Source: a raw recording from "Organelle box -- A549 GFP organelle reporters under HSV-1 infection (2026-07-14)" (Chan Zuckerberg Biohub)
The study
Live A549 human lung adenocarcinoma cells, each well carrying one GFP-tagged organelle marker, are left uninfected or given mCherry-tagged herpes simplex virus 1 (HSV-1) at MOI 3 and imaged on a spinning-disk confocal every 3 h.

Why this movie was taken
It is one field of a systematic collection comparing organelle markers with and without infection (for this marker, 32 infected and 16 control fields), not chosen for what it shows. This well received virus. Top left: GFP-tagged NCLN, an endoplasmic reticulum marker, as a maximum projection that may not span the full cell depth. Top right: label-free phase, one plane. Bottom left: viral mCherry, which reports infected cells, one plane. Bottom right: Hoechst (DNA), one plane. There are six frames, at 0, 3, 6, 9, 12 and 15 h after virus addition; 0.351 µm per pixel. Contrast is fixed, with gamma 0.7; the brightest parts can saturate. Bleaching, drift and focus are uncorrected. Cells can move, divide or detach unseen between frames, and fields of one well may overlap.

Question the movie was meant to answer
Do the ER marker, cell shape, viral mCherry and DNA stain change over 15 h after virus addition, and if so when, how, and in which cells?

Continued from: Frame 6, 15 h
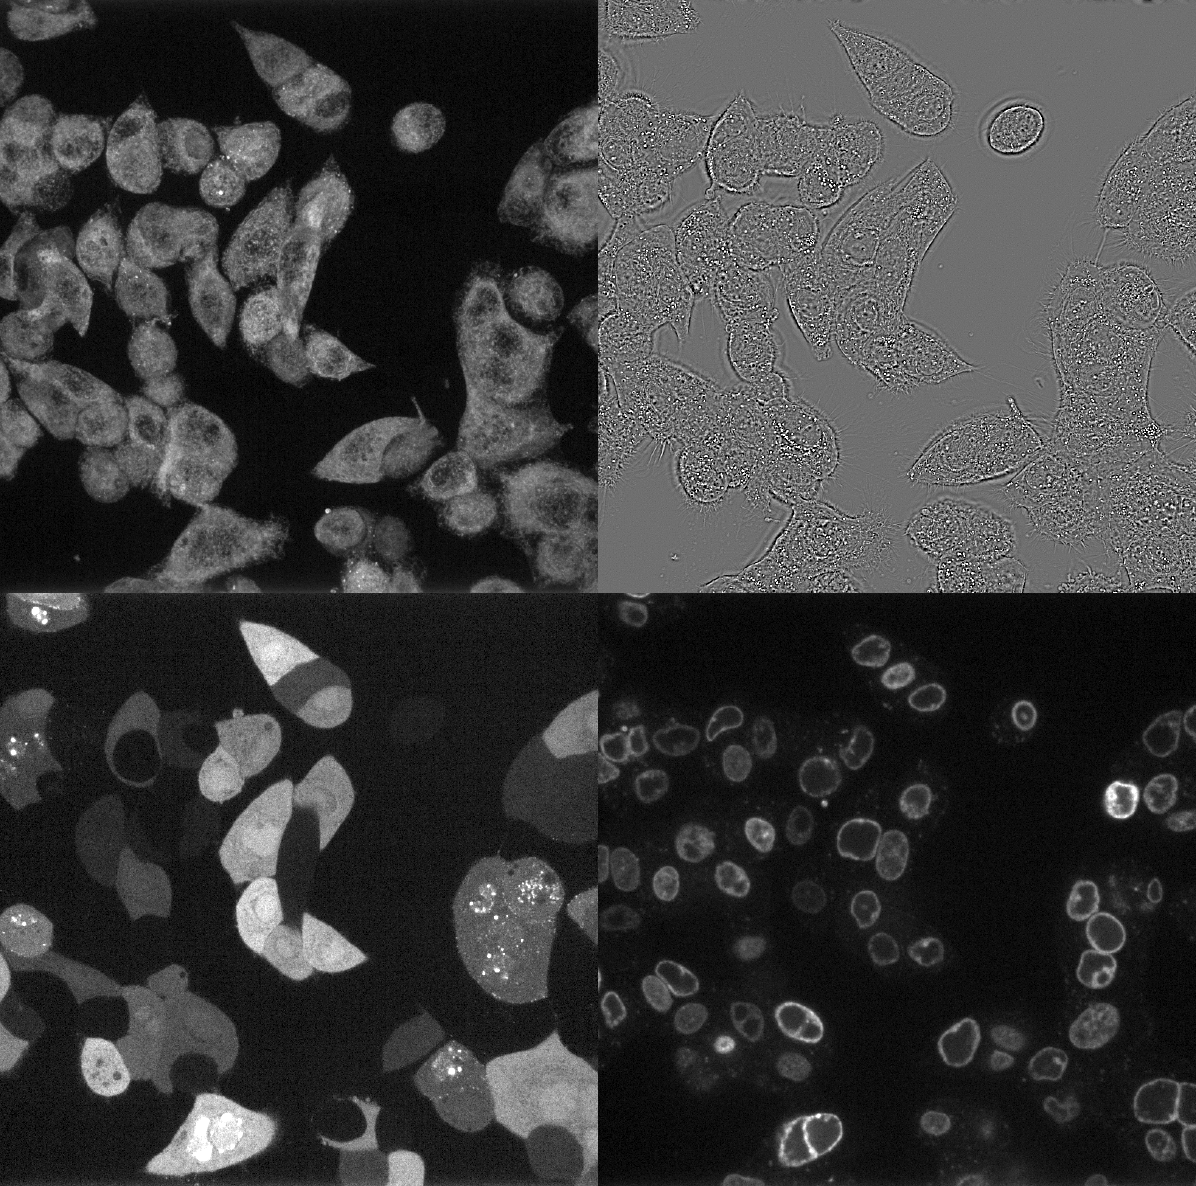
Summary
HSV-1 delivers its genome to the nucleus, where viral replication remodels host chromatin while the cytoplasm makes viral proteins. At 0 h these A549 cells formed a flat, cycling sheet without mCherry. At 3 h one cell had probably begun viral expression; at least eight were positive at 6 h, roughly twice as many at 9 h, and most by 12–15 h, some only faintly. Different genome doses, start times and later spread could all contribute.

The lead cell had one hollow, rimmed nucleus from 3 h and two by 9 h, with mCherry then increasingly concentrated over both. Other nuclei followed, consistent with replication compartments pushing chromatin outward. Cells rounded, retracted and lost contacts from 6 h, some reversibly; the lead cell contracted by 15 h. Between 9 and 12 h three right-hand cells probably fused into one body. The NCLN-marked ER persisted but increasingly covered nuclei in projection, probably because cells thickened. From other work, this membrane makes viral glycoproteins, so its persistence fits continued production, which the movie does not measure.

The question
Yes for all four, with different certainty. mCherry rises from 3 h, in different cells at different times, and never in the uninfected fields. Hoechst moves to nuclear rims in the same cells: at each time from 6 h, about 60–70% of positive nuclei are rimmed, against 5–14% of negative ones and 0–6% in uninfected fields viewed in focus. General Hoechst dimming is partly bleaching, since uninfected nuclei also lose a third to a half of their signal by 15 h, but nuclei here lose about two-thirds.

Cell shape changes clearly from 6 h. Cells cover 76% of the field at 0 h and 44% at 15 h, while uninfected fields fill in over the same period and keep dividing. mCherry-negative cells round too, so the change goes with the virus-treated wells rather than with reporter level. NCLN does not collapse. Its signal over the nucleus, relative to the cytoplasm around it, rises from about 0.7 to 0.9, but stays near 0.6–0.7 in uninfected fields. Its brightness falls to 62% of the start, against 76–86% in uninfected fields, so bleaching explains only part. Z-stacks are needed to separate thickening from ER remodelling or NCLN loss.

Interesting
1. Cells may fuse. Three separately outlined right-hand cells at 9 h share continuous NCLN and even mCherry at 12 h; their nuclei, at different stages then, are all rimmed or lobed at 15 h. The binucleate lead cell may have formed similarly by 3 h, less certainly. Fairly sure for the trio; a membrane marker and faster imaging would test this, and the virus strain matters because wild-type HSV-1 rarely makes syncytia [PMC5962101].

2. Bright mCherry puncta appear in several cells with modest diffuse signal, while many stronger expressers stay mostly diffuse (12–15 h). They could be assembly sites, aggregates or a different infection course. The contrast is clear, its meaning uncertain; identify the tagged protein, then combine z-stacks, capsid staining and electron microscopy.

3. Nuclear stage and reporter level can disagree: the isolated round cell has a rimmed nucleus with a central spot at 15 h but only faint mCherry, as does the late lower-left cell at 12 h. Reporter expression may lag replication, or rounding or stress may mimic remodelling. Fairly sure of the mismatch, not its cause; stain ICP4 and ICP8, and compare rounded uninfected cells.

